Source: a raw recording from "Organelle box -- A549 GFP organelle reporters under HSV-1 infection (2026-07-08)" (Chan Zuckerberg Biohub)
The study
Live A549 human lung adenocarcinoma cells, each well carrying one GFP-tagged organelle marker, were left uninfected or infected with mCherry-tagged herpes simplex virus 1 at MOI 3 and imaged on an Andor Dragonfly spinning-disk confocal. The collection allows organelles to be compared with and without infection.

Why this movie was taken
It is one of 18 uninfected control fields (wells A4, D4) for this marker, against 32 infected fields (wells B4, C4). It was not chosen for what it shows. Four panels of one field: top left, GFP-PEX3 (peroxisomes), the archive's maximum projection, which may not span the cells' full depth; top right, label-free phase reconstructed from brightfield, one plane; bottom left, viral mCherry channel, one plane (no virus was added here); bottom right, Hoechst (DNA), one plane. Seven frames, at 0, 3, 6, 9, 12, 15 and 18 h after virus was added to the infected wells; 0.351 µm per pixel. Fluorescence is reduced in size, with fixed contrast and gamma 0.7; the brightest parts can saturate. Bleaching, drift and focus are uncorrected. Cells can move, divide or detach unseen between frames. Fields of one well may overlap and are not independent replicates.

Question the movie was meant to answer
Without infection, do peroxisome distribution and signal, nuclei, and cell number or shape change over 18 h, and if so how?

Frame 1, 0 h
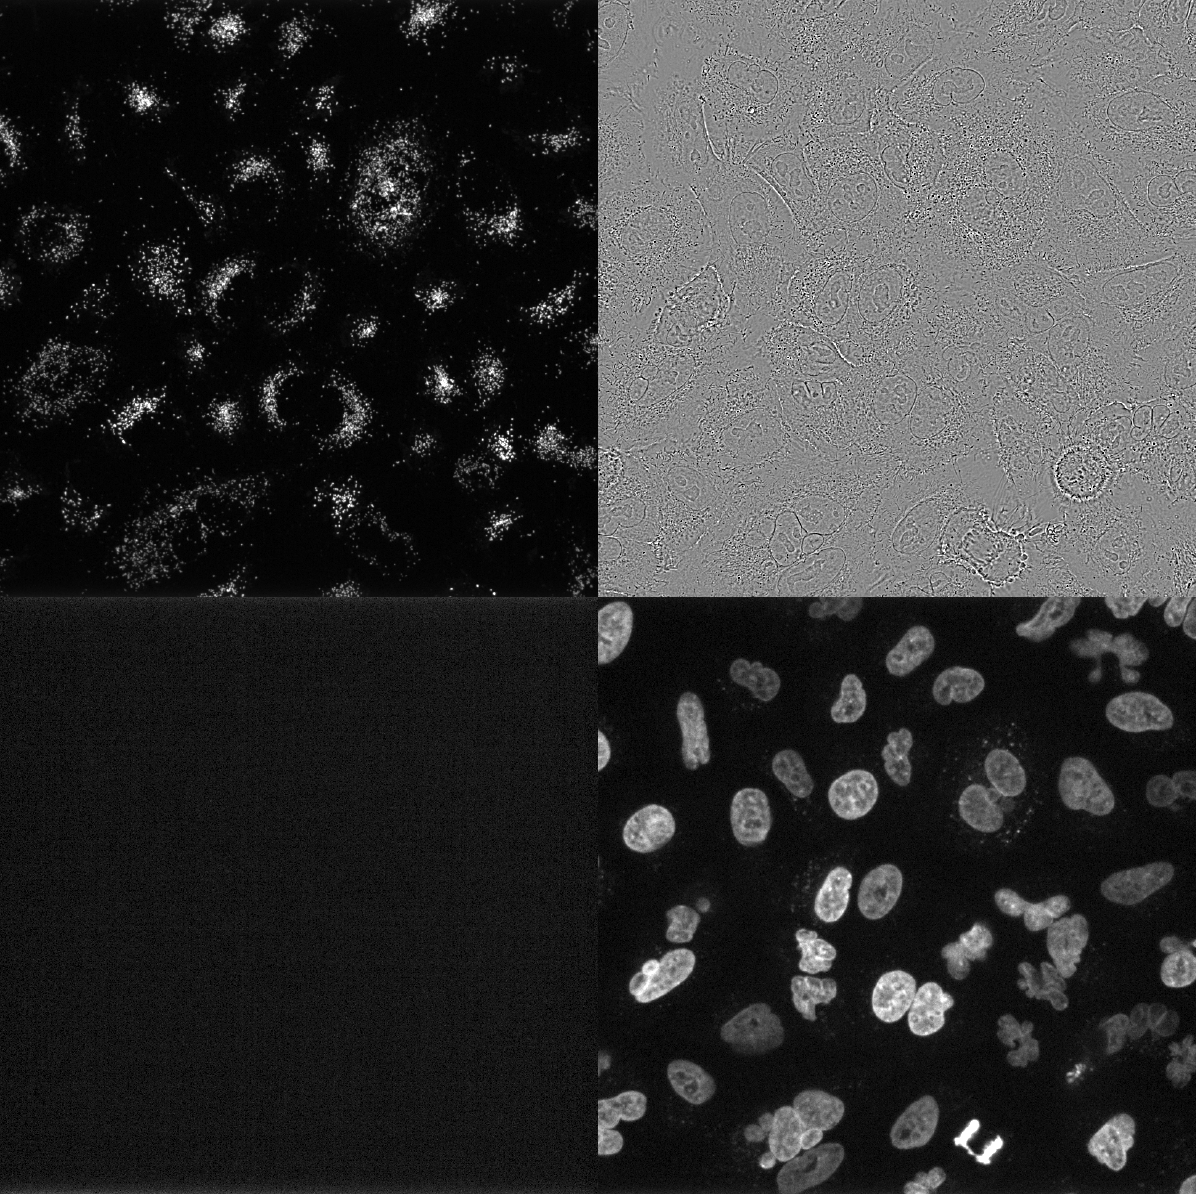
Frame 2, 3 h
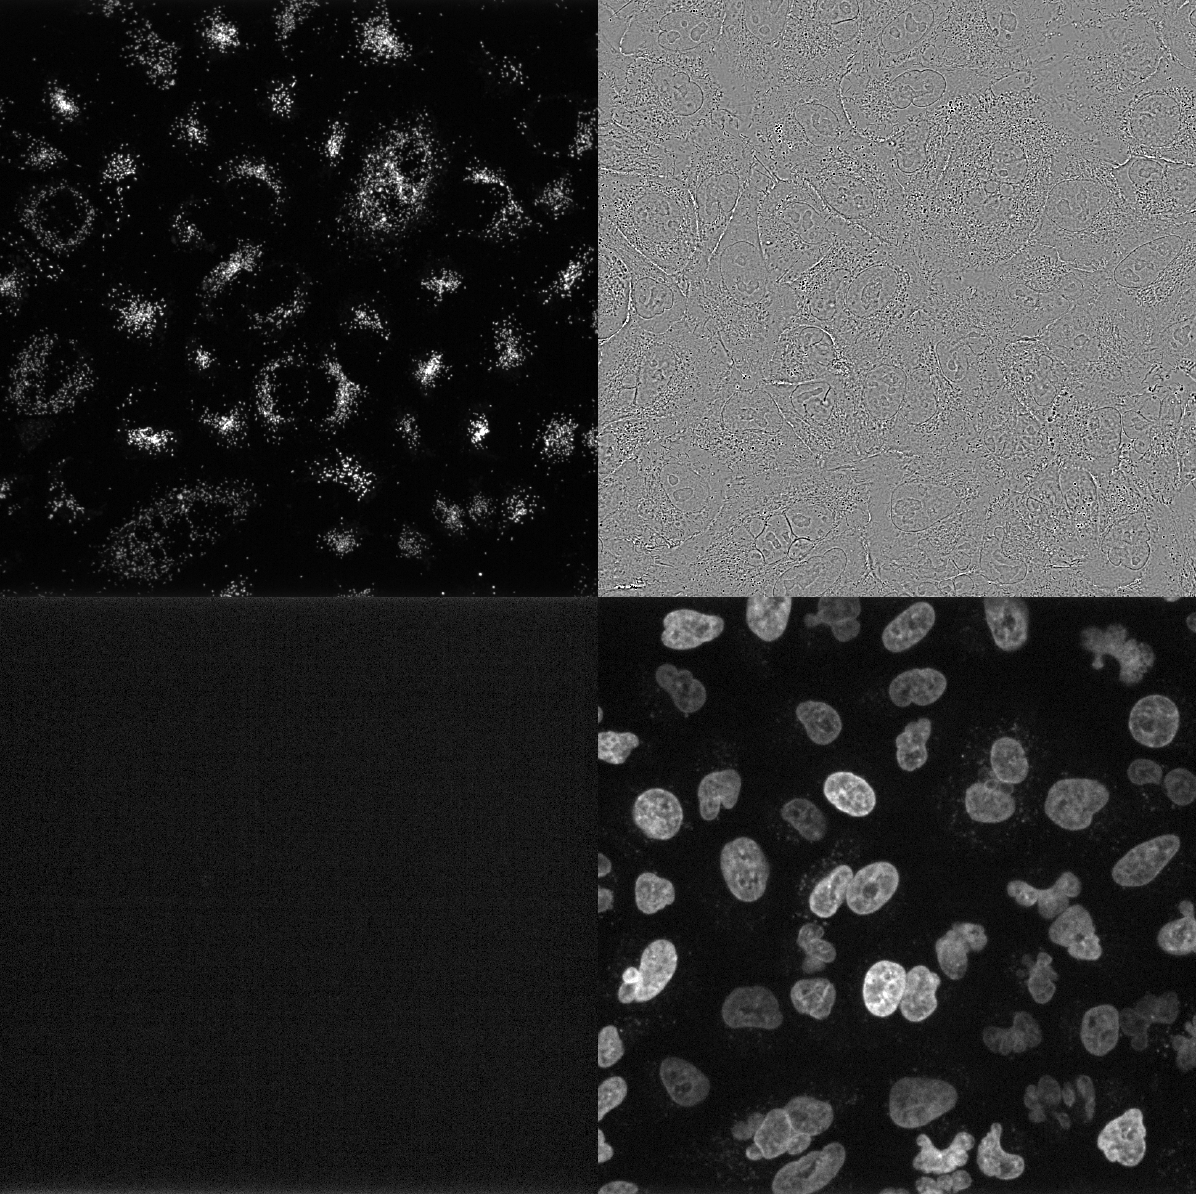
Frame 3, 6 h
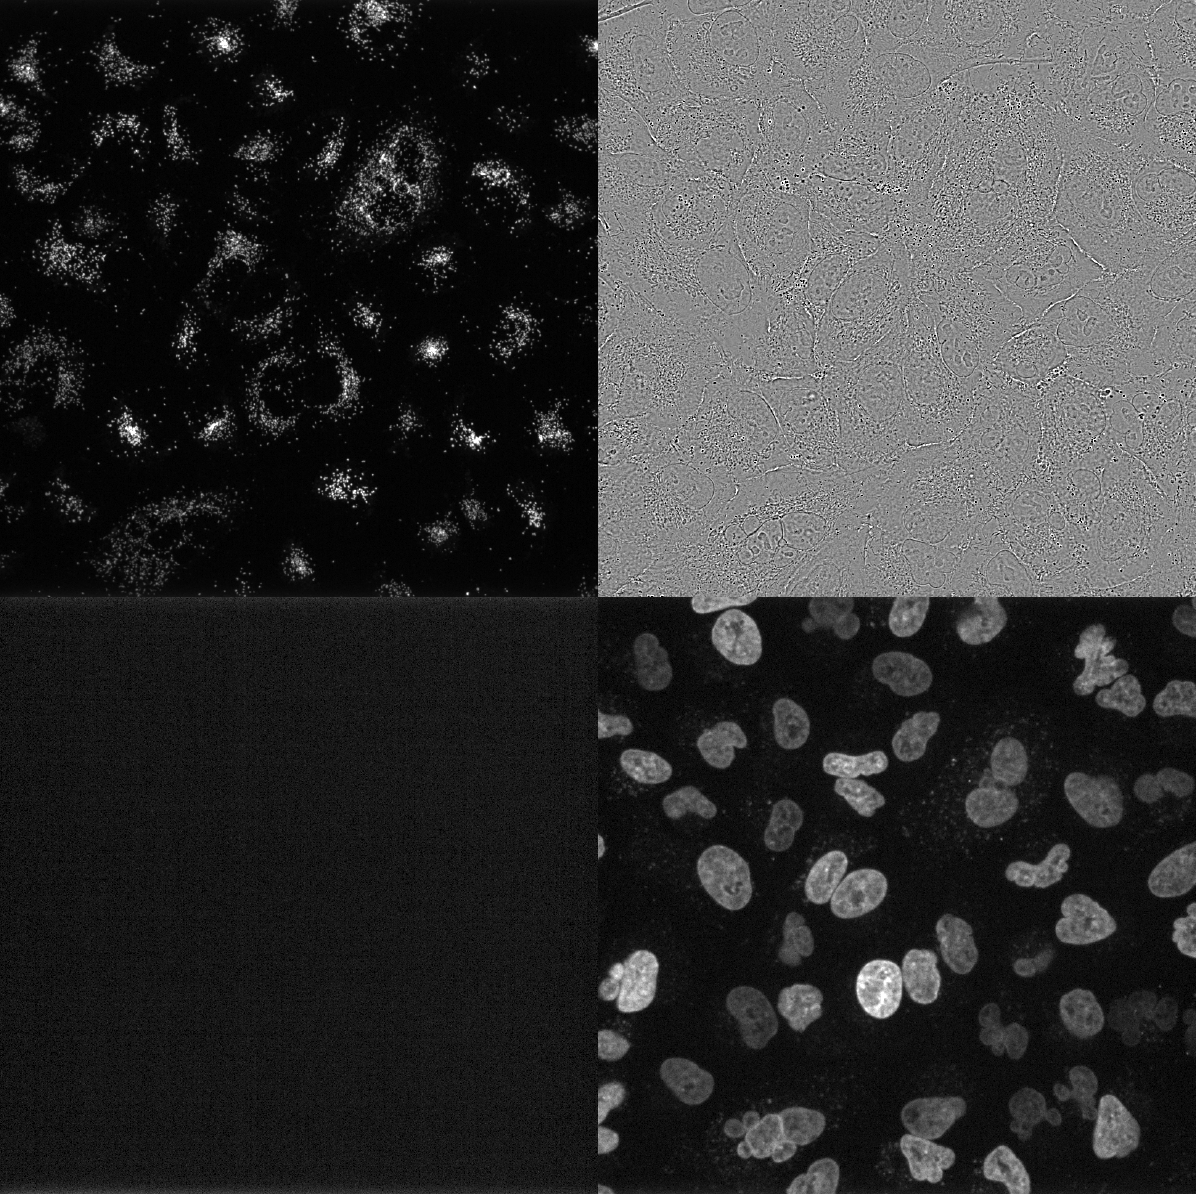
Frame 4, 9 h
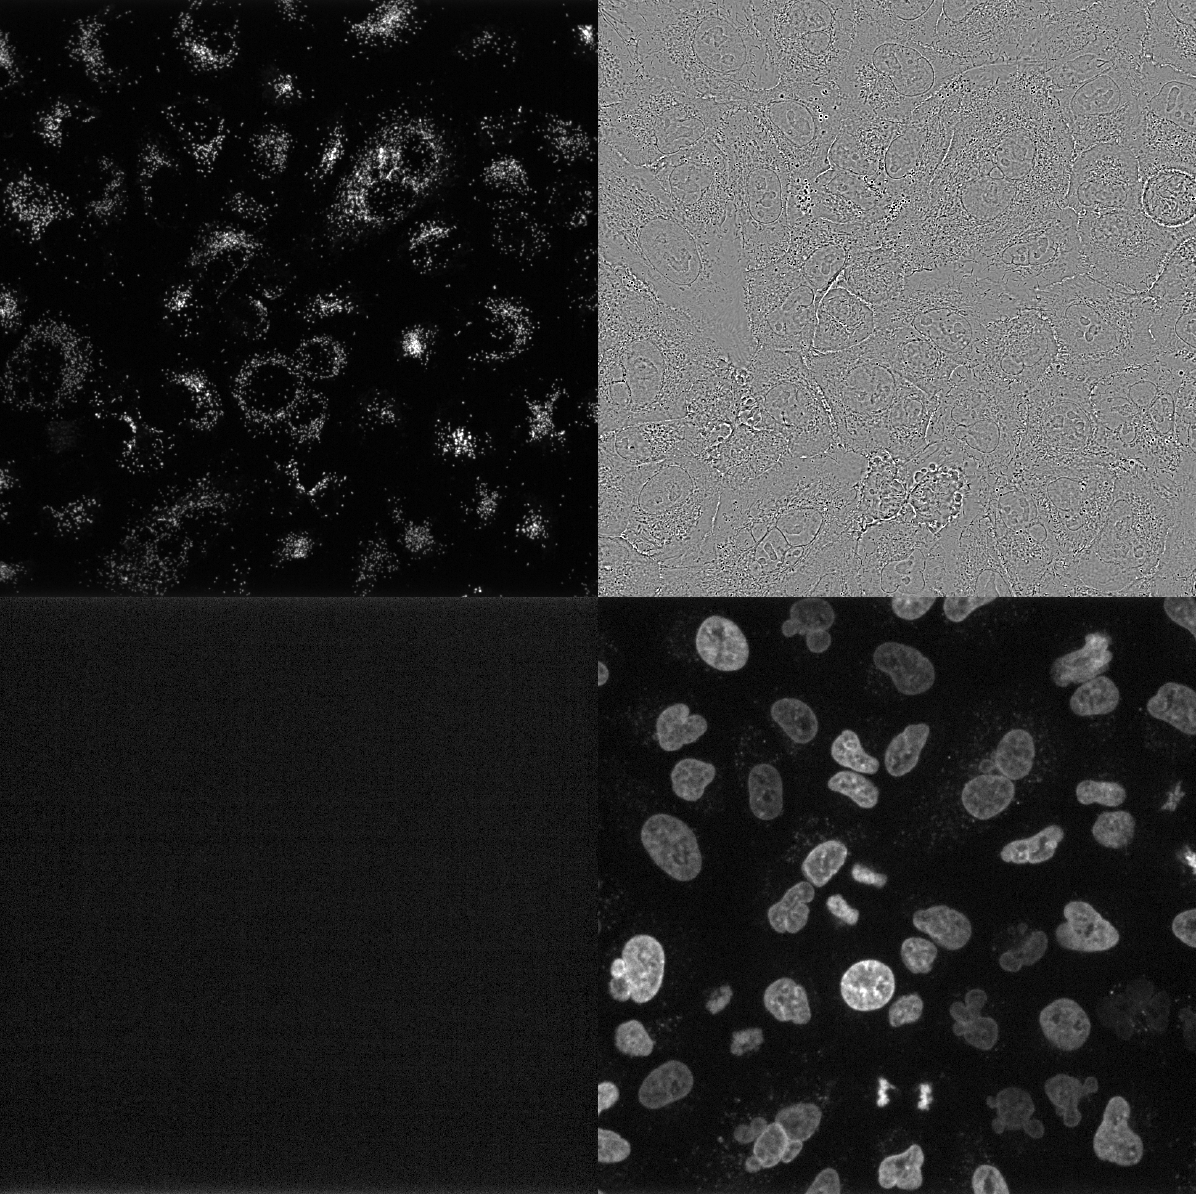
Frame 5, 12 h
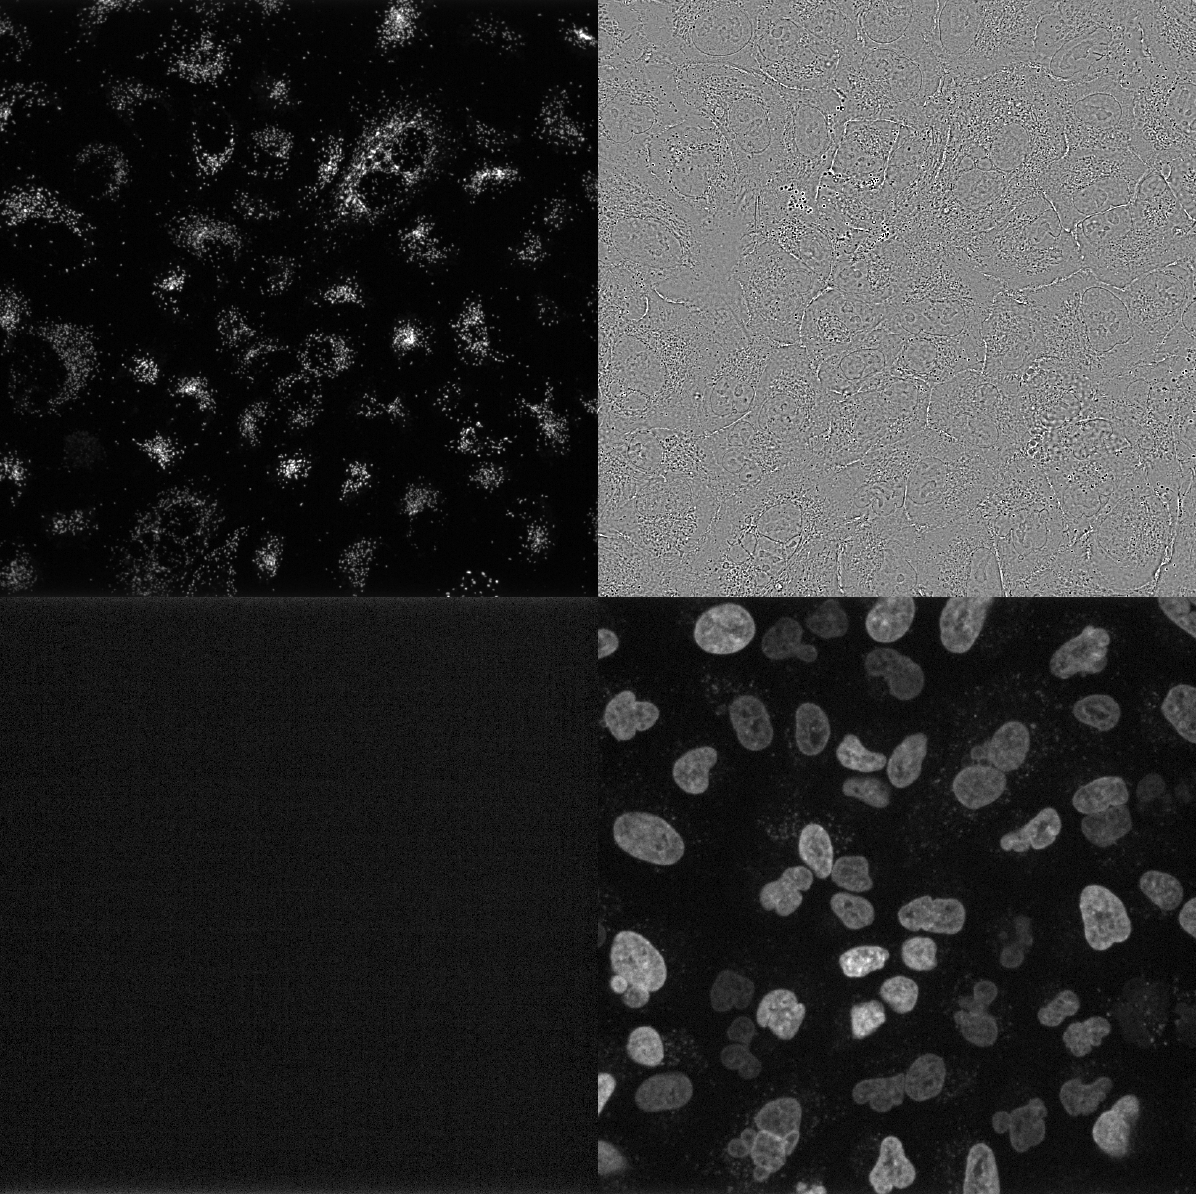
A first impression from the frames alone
Extranuclear Hoechst puncta begin in a few cells and spread through the layer while nuclei dim. In the frames, fine Hoechst-positive puncta surround the binucleate cell and a cell beside the central nuclei at 0 h. They become denser and much more widespread by 12-18 h, although nuclear Hoechst falls, so bleaching or a general change in signal does not explain the rise. Known: Hoechst is a weak base, and A549 cells have acidic compartments and can form lamellar bodies. Inference: dye leaves nuclei or medium and is trapped in acidic organelles. Cytosolic chromatin or mitochondrial DNA remains possible and would matter more, because cytosolic DNA sensing is a readout that HSV-1 studies rely on. The early start in the binucleate cell suggests that cell state sets the rate.

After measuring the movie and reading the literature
DNA-dye specks build up outside nuclei
In 4 of 4 uninfected fields of lung cancer cells, specks in the blue DNA-dye channel become more numerous outside the nuclei over 18 hours while the nuclei dim, but what the specks are was not tested, and a faint red glow at some of them is only a clue that they are not all DNA.

The decisive tests cannot be run here: there is no Hoechst-free well, no lysosomal or mitochondrial marker and no acid-blocking drug. The rise below is seen; its cause is untested.

In live cells Hoechst is expected in nuclei. In this uninfected A549 field small specks also lie in the cytoplasm, at first around one large binucleate cell and a few others. With dim nuclei excluded, they rise from 33 to 209 per 10^4 µm2, against matched negative counts of 3 and 29, with a dip at 9 h. Median nuclear signal falls by about a third. Nuclear objects with at least 2 specks per 100 µm2 go from 5% of 39 to 59% of 46, so about half the layer rather than nearly all. The binucleate cell ranks first or second in 7 of 7 frames, but it is one cell.

The rise occurs in 4 of 4 control fields from two wells. In well A4 the cells also became more numerous, and per-cell rises there are smaller. Two infected fields rise weakly and are hard to compare.

Could the imaging have made it? Hoechst is one plane, not a projection. Gamma was undone, and nuclear sharpness was flat from 9 to 18 h, but a height change is not excluded and sharpness changed early. Fixed pattern and noise do not explain it. Averaging matters for the next point: the red signal is visible only as an average.

No virus was added, so the red channel should be empty. Yet specks carry a faint red signal in 3 of 4 fields (0.82 to 0.94), positive in 25 of 27 field-frames over all four, and not at displaced positions. Over 1,007 nuclear objects there is none (-0.08±0.05). Some specks therefore do not look like nuclear Hoechst-DNA, which favours vesicles that trap dye or glow themselves. Against this, A4_1 shows no clear red signal (0.20±0.13), only 56% of specks in the main movie exceed local red against 49% of displaced points, red hardly scales with Hoechst, and it is highest at 0 h. The later specks could differ in kind, and mitochondrial DNA stays possible. Specks do not match peroxisomes in this movie, though some frames of other fields showed a weak match.

The first reader's observation holds; acidic trapping is plausible but unproven, and transfer from nuclei is not shown. The record does not mention specks. The nearest opened paper images dye-stained nucleoids in HeLa cells; this Hoechst time course was not found in limited searches. The practical message is to include a Hoechst-free control before reading late cytoplasmic Hoechst specks as viral or leaked DNA.

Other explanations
1. Mitochondrial DNA nucleoids becoming visible, about 20%. For: many dim, dispersed specks; nucleoids take live DNA dyes; A4_1 and most single specks lack clear red. Against: the average red signal in 3 of 4 fields, absent from nuclear DNA. A mixture is possible.
2. Cytosolic chromatin, about 3%: specks are tiny and numerous in many cells of healthy-looking wells; same red argument.
3. Height or focus drift as main cause, about 8%. For: one plane; sharpness shifts early. Against: flat sharpness 9-18 h; rise in 4 of 4 control fields.
4. Peroxisomes or GFP leak, about 2%. In main z is -1.0 to 1.4 in 7 of 7 frames, while planting 30% of specks on GFP peaks gives 7.7-20. Against this rejection: z reached 3.7 in A4_1 at 3 h, 2.3 in A4_5 at 9 h, 2.0 in D4_5 at 0 h and 4.1 in infected C4_7 at 9 h; pooled A4_1 GFP excess 4.30±0.87. GFP is a projection.
5. Noise, camera pattern or dim nuclei miscounted: rejected as the whole effect.
6. Dye moving from nuclei to specks: not shown. Bleaching, division, loss and uptake from medium are not separable; the dye protocol is not recorded.

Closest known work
Nearest opened: PMC5595809 (passages). Live HeLa nucleoids stained with SYBR Green I, 490-982 per cell over the cycle, by spinning disk. Same: many dye-positive dots outside nuclei. Differs: another dye and cell; the passages show no general rise with nuclear dimming. Left as new: the 18 h time course with Hoechst in A549, without identity.
Other opened: PMC6143240 (passages): DAPI and other dyes label live nucleoids, Hoechst used for nuclei. PMC11468280, PMC6123973: live Hoechst imaging, no extranuclear dots in the passages returned. PMC12407279 and PMC1971566: keywords gave no match.
Not opened, abstracts only: PMC6756094 (palbociclib trapped in acidic vesicles); PMC6315953 (fluorescent PD173074, lysosomal sequestration in lung cancer cells). Both concern other compounds, so they support only that such trapping occurs.
The search covers titles and abstracts; the final two were refused, so absence in print is not established.

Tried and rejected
- Low speck threshold: negatives equalled positives; dropped.
- First nuclear mask: let dim late nuclei into the cytoplasm; replaced by a strict mask, rise kept.
- Speck density against nuclear brightness in main: rho -0.08 to 0.08, no support for direct transfer. Elsewhere inconsistent: 0.30 (p 0.042) in D4_5 at 18 h, -0.60 (p 0.0019) in infected B4_7 at 9 h; many tests, uncorrected.
- Density against nuclear area: rho 0 to 0.34 in main, lowest p 0.032, uncorrected, gone at 18 h. Cell state setting the rate rests on 1 cell.
- More red specks with time: not seen, noise-limited.
- Reports of Hoechst in cytoplasm or lysosomes: none in opened passages.

